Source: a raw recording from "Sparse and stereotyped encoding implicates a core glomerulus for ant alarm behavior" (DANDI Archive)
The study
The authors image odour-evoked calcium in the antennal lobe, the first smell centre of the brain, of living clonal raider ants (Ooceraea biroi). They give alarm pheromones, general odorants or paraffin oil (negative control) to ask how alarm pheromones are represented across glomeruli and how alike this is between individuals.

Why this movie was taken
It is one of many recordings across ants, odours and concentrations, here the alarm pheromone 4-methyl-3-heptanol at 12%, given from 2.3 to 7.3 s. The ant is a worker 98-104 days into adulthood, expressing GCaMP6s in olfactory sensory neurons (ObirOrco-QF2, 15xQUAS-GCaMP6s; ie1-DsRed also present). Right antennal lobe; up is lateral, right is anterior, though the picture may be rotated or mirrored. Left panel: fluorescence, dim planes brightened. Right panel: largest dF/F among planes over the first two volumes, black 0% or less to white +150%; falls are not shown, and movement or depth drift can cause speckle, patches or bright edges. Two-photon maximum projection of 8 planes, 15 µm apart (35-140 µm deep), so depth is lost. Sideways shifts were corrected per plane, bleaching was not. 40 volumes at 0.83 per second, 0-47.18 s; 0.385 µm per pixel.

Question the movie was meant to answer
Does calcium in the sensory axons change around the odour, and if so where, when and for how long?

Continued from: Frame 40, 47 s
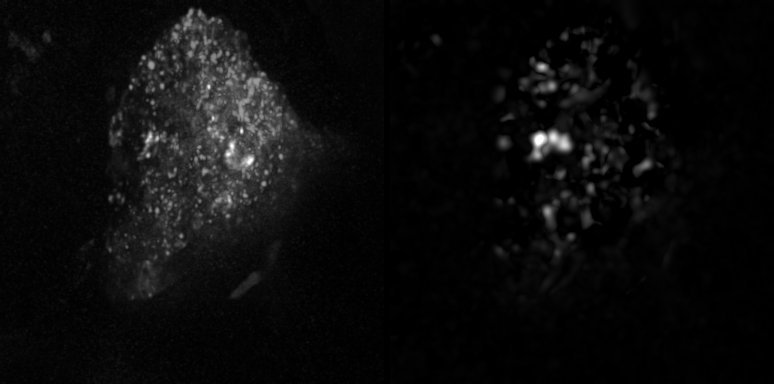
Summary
Olfactory sensory axons carry odour signals from the antenna into the glomeruli of the antennal lobe. When receptor-Orco channels open, the neurons fire, calcium enters their terminals and GCaMP6s brightens. In insects generally, each glomerulus collects axons sharing a receptor, so an odour should raise calcium within fixed, glomerulus-sized territories. In this ant, alarm pheromones excite only a few of about 500 glomeruli (PMC11265976).

The lobe starts at rest, its dF/F map nearly empty at 0 s. Near the end of the 4-methyl-3-heptanol pulse (2.3-7.3 s), one posterior spot about 4 µm across lights up at 6 s, peaks at about +85% at 8 s and fades by 18 s. The same spot brightens again at 22 s, peaks at about +115% at 23 s, fades through 39 s, and brightens a third time from 44 s to the end. Both declines halve in 5-6 s, as calcium and GCaMP6s would, and do not follow the rest of the lobe. Most other changes probably come from the brain shifting in depth: a smooth central arc appears at about 17, 22, 28, 31, 34 and 40-42 s, and patches across the lobe appear from odour onset, clear at 19 s, then return. The lobe moves most abruptly at 45 s.

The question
This movie answers the question only partly. Calcium does very probably change in one small posterior group of sensory axons, starting 3-4 s after odour onset, an expected delay in these recordings, and lasting about 12 s. But the same axons brighten twice more without any odour, so the first episode may be a response or a spontaneous burst. A repeat of this odour in the same ant shows no comparable step there, though that trial also moves. The sensory axons show no widespread calcium rise that can be tied to the odour: the lobe-wide patches begin at odour onset and come and go together, and the arc crosses many glomeruli and vanishes too fast for GCaMP6s. Without a paraffin-oil comparison a response cannot be established, and weak rises or falls could be hidden, so the lobe cannot be called unresponsive.

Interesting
1. One posterior group of axons brightens three times in the same place, and a lateral spot brightens once at 42-44 s. Spontaneous firing is the likeliest cause of the later episodes; another ant given the same odour also shows late local transients that fade at a similar rate. Confidence in calcium is fairly high, but in what drives it, low. Stray odours could also act. Recordings without odour, finely spaced planes and a calcium-independent marker would separate these.

2. The central arc returns six times in nearly the same form. The brain may move repeatedly between similar positions, driven by muscle or body-fluid pumping. I am fairly confident of movement but not of its cause, and the uneven gaps show no clear rhythm. Faster imaging alongside video of the body could test this.

3. The brightest curved structure is strongly fluorescent at rest but never clearly rises, and it slowly dims. Its axons may have dense labelling, high resting calcium or receptors insensitive to this odour; near-saturated indicator could hide a response, and bleaching or drift could explain the dimming. Confidence is low. A reference marker, lifetime imaging and an odour panel would help.

